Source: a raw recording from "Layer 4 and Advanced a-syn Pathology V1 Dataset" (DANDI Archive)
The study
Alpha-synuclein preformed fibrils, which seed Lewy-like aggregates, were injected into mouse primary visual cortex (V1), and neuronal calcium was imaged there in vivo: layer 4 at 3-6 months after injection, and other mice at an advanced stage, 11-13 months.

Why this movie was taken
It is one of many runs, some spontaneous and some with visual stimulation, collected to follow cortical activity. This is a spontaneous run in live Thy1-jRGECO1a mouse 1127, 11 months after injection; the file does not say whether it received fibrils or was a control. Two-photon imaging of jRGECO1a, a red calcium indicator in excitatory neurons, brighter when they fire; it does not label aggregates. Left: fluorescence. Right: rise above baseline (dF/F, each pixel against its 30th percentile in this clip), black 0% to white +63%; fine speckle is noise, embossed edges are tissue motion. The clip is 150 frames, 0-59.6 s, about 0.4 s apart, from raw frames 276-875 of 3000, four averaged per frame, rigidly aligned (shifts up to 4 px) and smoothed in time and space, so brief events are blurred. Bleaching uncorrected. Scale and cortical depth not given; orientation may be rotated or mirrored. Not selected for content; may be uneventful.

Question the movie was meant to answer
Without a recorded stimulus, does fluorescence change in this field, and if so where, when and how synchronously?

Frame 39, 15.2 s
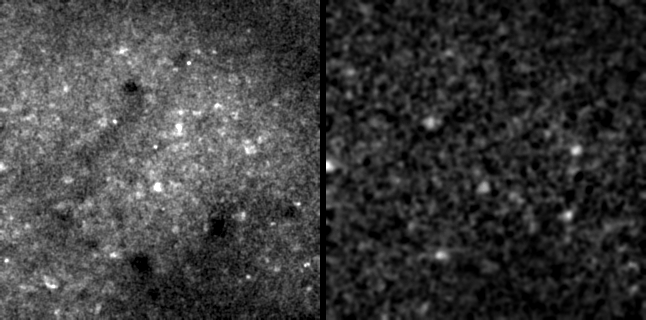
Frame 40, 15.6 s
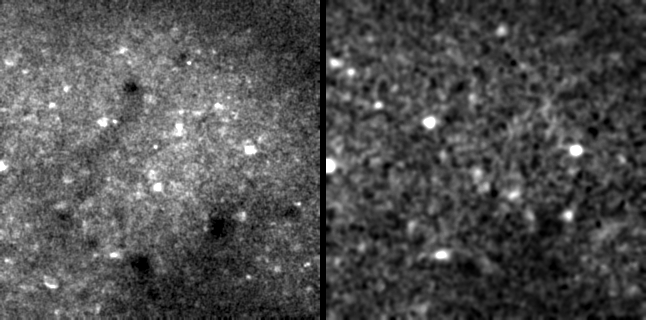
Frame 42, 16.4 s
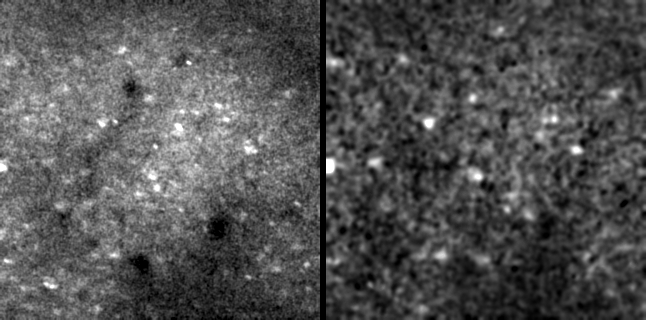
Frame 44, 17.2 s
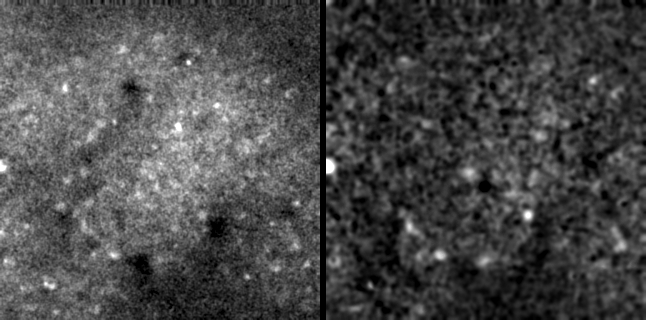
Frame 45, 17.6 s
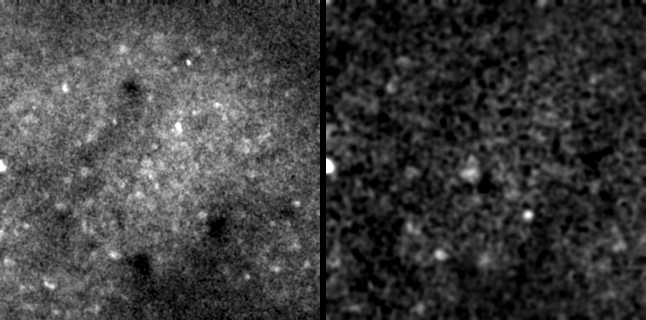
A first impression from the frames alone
One long activation made of three field-wide pulses, with falls that fine structure does not explain. Seen: haze reaches about 21% at 16.0 s, rebounds to 14-15% at 20.0 s, drops to baseline by 21.2 s, and pulses again to about 12% at 22.8 s. The crests get smaller and lie about 3-4 s apart. The punctum below centre is missing throughout, so the tissue stays displaced while the haze rises and falls. Inference: the displacement behaves like one sustained step and the haze like repeated pulses, so displacement alone is a poor explanation. Repeated recurrent or arousal-linked volleys in one behavioural episode would fit. Three crests cannot establish a rhythm.

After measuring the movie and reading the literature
Stuttering field-wide brightening around tissue movement
The whole imaged patch brightened in several bursts over about nine seconds while the tissue shifted and came back at least twice, which is most simply ordinary brain activity accompanying movement, though some of the brightening may come from the movement itself.

In one spontaneous event of one movie, excitatory neurites across the V1 field brightened together, fell back and brightened again over about nine seconds. What cannot be tested should come first: there is no behaviour record, no calcium-independent channel and no z-stack, and the mouse's injection is unknown. Cause is therefore inference throughout.

The haze is real. It crests at +20.7, +14.5 and +11.9% with a return to -0.8%, survives masking of active cells, and crest 2 peaks at the same frame in 16 of 16 tiles. A smaller crest at 18.4 s is present in 16 of 16 tiles, so 'three' and 'getting smaller' are not firm. Averaging and smoothing could merge pulses, not invent them.

The claimed sustained displacement is not there. The one punctum used is atypical and itself recovers in stages. Of 60 static puncta, 24 are dim at frame 46, 2 at the trough and 12 at frame 57, and whole-field structure is normal at the trough. Displacement thus comes and goes like the haze, which removes the reader's argument against motion.

Motion alone still fits poorly, for another reason: sizes do not match. Haze of 20.7% comes with 18 of 60 puncta dim, 8.5% with 24, about 13% with 5, and 4.2% with 10. Different cells light at successive crests, and some fade within two seconds. Against this, masked structure is as altered at crest 2 (0.775) as at crest 3 (0.774), haze and structure correlate at -0.82, and structural components fit 81% of haze variance. I therefore give calcium as the main source about 65%, with a depth contribution likely, and do not claim that any crest was free of movement.

In other movies field-wide crests of at least 8% occur in 5 of 5, clustered spontaneous crests in 1 of 4, and the declining three-crest pattern in 0 of 4. It is not a repeatable signature.

Coherent neuropil modulation in V1 is already published (PMC5519560), as are depth artefacts during locomotion (PMC7318612) and movement-bout signals across cortex (PMC10238096). After fibrils, stronger whisking responses are known in S1 (PMC8643497). Excitatory V1 cells respond little to running in darkness (PMC5030095), a caution against a simple running account. What is left as new is one event's time course. All 3000 raw frames with behaviour, a reference channel and a z-stack would settle it.

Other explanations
1. Depth shift alone: about 15%. For: every crest has some structural change; a fit outside the event (8 components) predicts 10.0 of 20.7, 4.7 of 14.5 and 3.0 of 11.9 points. Against: haze and displacement sizes do not match. Untested without a z-stack.
2. Roughly equal calcium and depth contributions: about 12%. Crests 1 and 3 are the most exposed.
3. Recurrent volleys generated in cortex without movement: about 5%. For: crest 2 with 55 of 60 puncta not dimmed. Against: changed structure at crest 2, and displacement on either side.
4. Laser power or detector change: about 3%. Against: different cells at each crest and real structural change. A purely multiplicative change was not excluded by the vessel test.
Fibril-related hyperexcitability is a possible modifier, not a separate source of light: about 4%, untestable here because injection status is unknown.

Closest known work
Nearest: PMC5519560 (passages opened): neuropil modulation in mouse V1 is coherent to at least 200 um and depends on state. Same: synchronous field-wide neuropil signal. Differs: grating trials, OGB/GCaMP6s, frames with large motion excluded. Left as new: only the stuttering time course of one event, which is not a finding by itself.
PMC7318612 (passages opened): z-motion during locomotion in V1 makes small structures brighten or dim and changes the apparent correlation with running. Same: puncta dimming. Differs: synaptic reporter, reference volume.
PMC8643497 (passages opened): 9 months after striatal fibrils, S1 neurons show more activity, larger whisking responses and higher correlation during whisking. Differs: cells, S1, known groups.
PMC10238096 (passages opened): whisking and walking bouts drive coordinated neuromodulatory axon signals across cortex; motion controlled with blebs. Differs: cholinergic and noradrenergic axons.
PMC5030095 (passages opened): excitatory V1 cells are largely non-responsive to locomotion in darkness; speaks against assuming a simple running response.
PMC6181368 (passages opened): Thy1-jRGECO1a half-decay 110-180 ms, fast enough for the falls.

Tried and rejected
Vessel shadows: two of three lie on the display floor (about 91 counts), so only one could be used. Punctum contrast relative to local brightness: dropped because haze dilutes it; replaced by absolute excess. Structural-component regression: not decisive. Predicting haze from displacement outside the event (and masked structure): the fits have no slope to speak of, so their low predictions are not evidence. Edge replication to recover applied shifts: uninformative. Lag test: peak at zero lag; order within a pulse is not resolved at 0.4 s with neighbour smoothing. Simulated extra shot noise lowers structure correlation only from 0.794 to 0.780, against 0.705 seen at crest 1, so structural change is real.
PROCESSING: four-frame averaging and 1-2-1 smoothing blur and merge pulses and cannot create separate crests of 9-20%; they can hide more pulses and alter depths of troughs. The percentile baseline moves all values together. Only 600 of 3000 raw frames are in the clip, so rate and typicality in the run are unknown. Rigid alignment does not correct depth or within-frame motion.

